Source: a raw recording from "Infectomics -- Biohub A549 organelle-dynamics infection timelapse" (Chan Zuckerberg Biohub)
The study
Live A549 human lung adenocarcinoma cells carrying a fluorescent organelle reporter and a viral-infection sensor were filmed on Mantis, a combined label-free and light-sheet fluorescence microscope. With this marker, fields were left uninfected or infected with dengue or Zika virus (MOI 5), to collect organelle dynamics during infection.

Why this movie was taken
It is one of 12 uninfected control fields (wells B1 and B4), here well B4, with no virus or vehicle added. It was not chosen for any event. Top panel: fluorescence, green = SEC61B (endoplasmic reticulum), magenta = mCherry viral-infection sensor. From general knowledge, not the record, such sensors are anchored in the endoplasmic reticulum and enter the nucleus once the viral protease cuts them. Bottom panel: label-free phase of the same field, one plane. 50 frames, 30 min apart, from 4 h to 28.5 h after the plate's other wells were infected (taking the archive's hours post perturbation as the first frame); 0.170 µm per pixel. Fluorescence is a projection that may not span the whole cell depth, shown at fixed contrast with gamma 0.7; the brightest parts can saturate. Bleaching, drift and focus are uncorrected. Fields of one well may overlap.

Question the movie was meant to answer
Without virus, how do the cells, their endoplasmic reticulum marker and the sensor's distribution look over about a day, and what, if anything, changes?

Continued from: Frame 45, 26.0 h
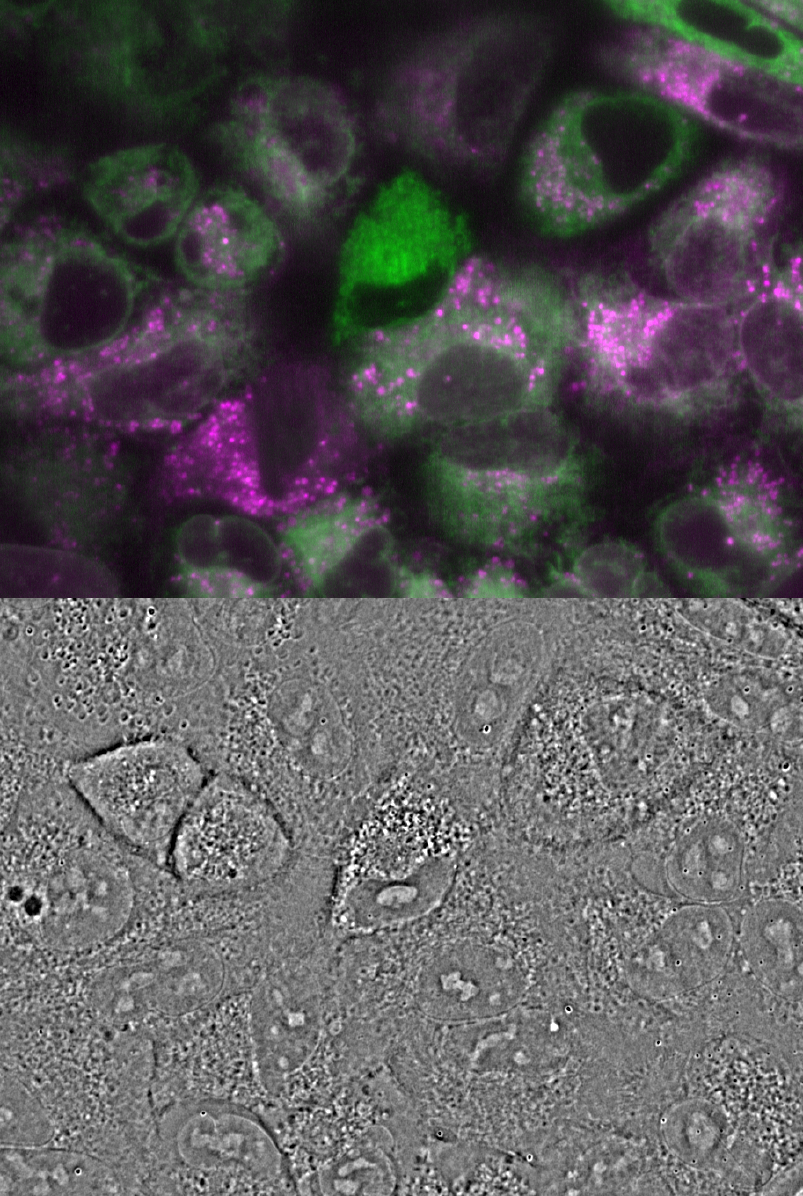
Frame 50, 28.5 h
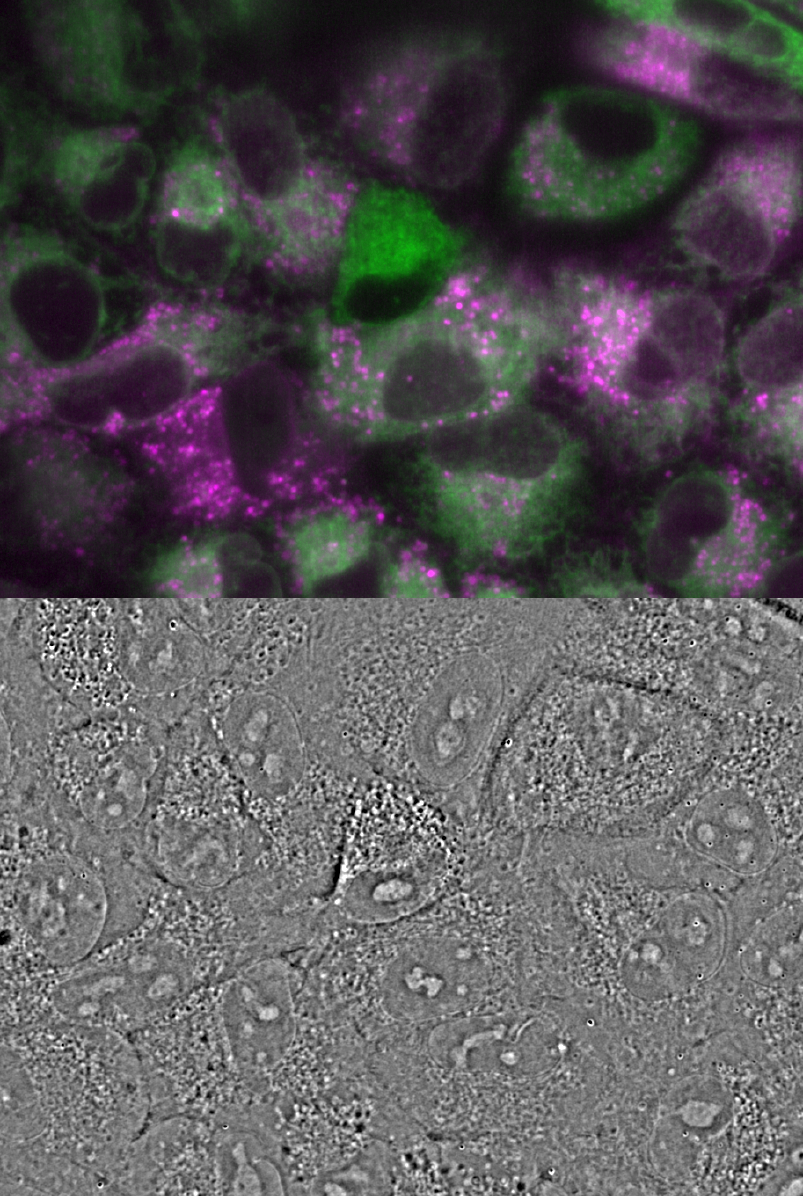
The newest daughter pair returns to interphase, closing the movie with the division cycle intact. Both flatten abruptly by 26.5 h, as cortical tension relaxes and adhesion resumes. Their SEC61B-rimmed nuclei then enlarge more slowly, one already lobed at 27 h, and nucleoli are distinct in phase by 27 h, fitting resumed ribosomal RNA synthesis. Sensor puncta look sparser, but section level could explain that.

The cell to their upper right extends puncta-bearing cytoplasm into the space beside the brightest SEC61B cell by 27 h, probably spreading where the rounding cell withdrew. The brightest cell remains contracted, its left flank steep and its nucleus curved.

At 27 h a lower section makes most nuclei sharply dark, yet the cell right of the brightest one stays grey inside. The difference is SEC61B: its nuclear mCherry is about the same as in its right-hand neighbour and has not climbed, so ER haze above or below the nucleus explains it better than cleavage.

Over the day, then, cells crowd, reshape and divide, ER organisation survives each mitosis, puncta persist, and nuclei keep only a low, even mCherry level without filling.

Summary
These uninfected A549 cells behave as a spreading, proliferating epithelial patch. At 4 h they border a cell-free gap; edge cells extend lamellae into it from about 7.5 h, only a remnant is left by 16 h, and no opening remains in view by 17.5 h. Spreading, and later division, probably both contribute. Cells rounded for mitosis at 13–13.5 h, 14–14.5 h, 24–24.5 h and 25–26 h, each leaving two daughters; roundings of two separate cells at 10.5 h, and of single cells at 13.5 h, 14.5–15 h and 21 h, were probably also mitotic. SEC61B marked the ER throughout: it lined interphase nuclei, surrounded a zone of probable chromosomes in mitosis, and rimmed daughter nuclei again within about an hour in the clearest case. Daughters flattened abruptly, then their nuclei enlarged. Sensor puncta stayed clustered beside nuclei and passed to daughters, probably with centrosomes. Between divisions, cells contracted, crowded and turned their nuclei. Most field-wide fading of the ER was a change in optical section, not physiology.

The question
Largely answered for this field. Without virus, the cells stay alive and dividing, the ER keeps its perinuclear density, nuclear rim and peripheral network, and the sensor remains mostly in cytoplasmic puncta. Nuclei are not free of mCherry: sensor-expressing cells hold a low, even nuclear level from the start, roughly that of their dimmest cytoplasm, while the sensor-poor brightest SEC61B cell has almost none. Out-of-focus cytoplasm or a small soluble pool could explain it. In three nuclei followed over the day it stays level or falls, and the greyish nucleus right of the brightest cell owes its look mainly to SEC61B haze. By contrast, in a dengue-infected well of the same plate, measured nuclei hold at least five times as much mCherry by 13.5 h. What changes here is density, cell shape, position and cell-cycle stage. Slow trends in total marker level cannot be judged, because focus, section and bleaching are uncorrected, and one field shows few cells.

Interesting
1. The sensor is largely punctate before any virus is present (4 h onward). It may be accumulating in lysosomes through turnover of ER membrane. Puncta do not block the response, since cells in the dengue well also begin with puncta and still fill their nuclei, but they may reduce the pool available for cleavage. Their identity is only probable. Test with LAMP1 or LysoTracker co-imaging, autophagy inhibition, and sensor response plotted against punctate fraction.

2. Several nuclei are lobed or deeply notched, some soon after mitosis (16 and 19.5 h), often facing the puncta, and one carries a SEC61B- and sensor-bearing spot from 18 h until it divides after 25 h, probably an envelope invagination. Centrosomal microtubules may indent the envelope, or chromosomes may gather unevenly at mitotic exit. I am confident of the lobing and the spot, not the cause. Test with three-dimensional DNA, lamin and centrosome imaging, brief nocodazole after mitosis, and reporter-free A549 cells.

3. The brightest SEC61B cell stays granule-rich, becomes steep-sided and never visibly divides in 24.5 h. Heavy SEC61B expression might stress the ER and slow cycling, but this is a weak guess: the sensor-rich cell and the cell right of the brightest one do not divide either. Test by sorting cells by SEC61B level, then measuring division times, ER-stress markers and neutral-lipid staining.

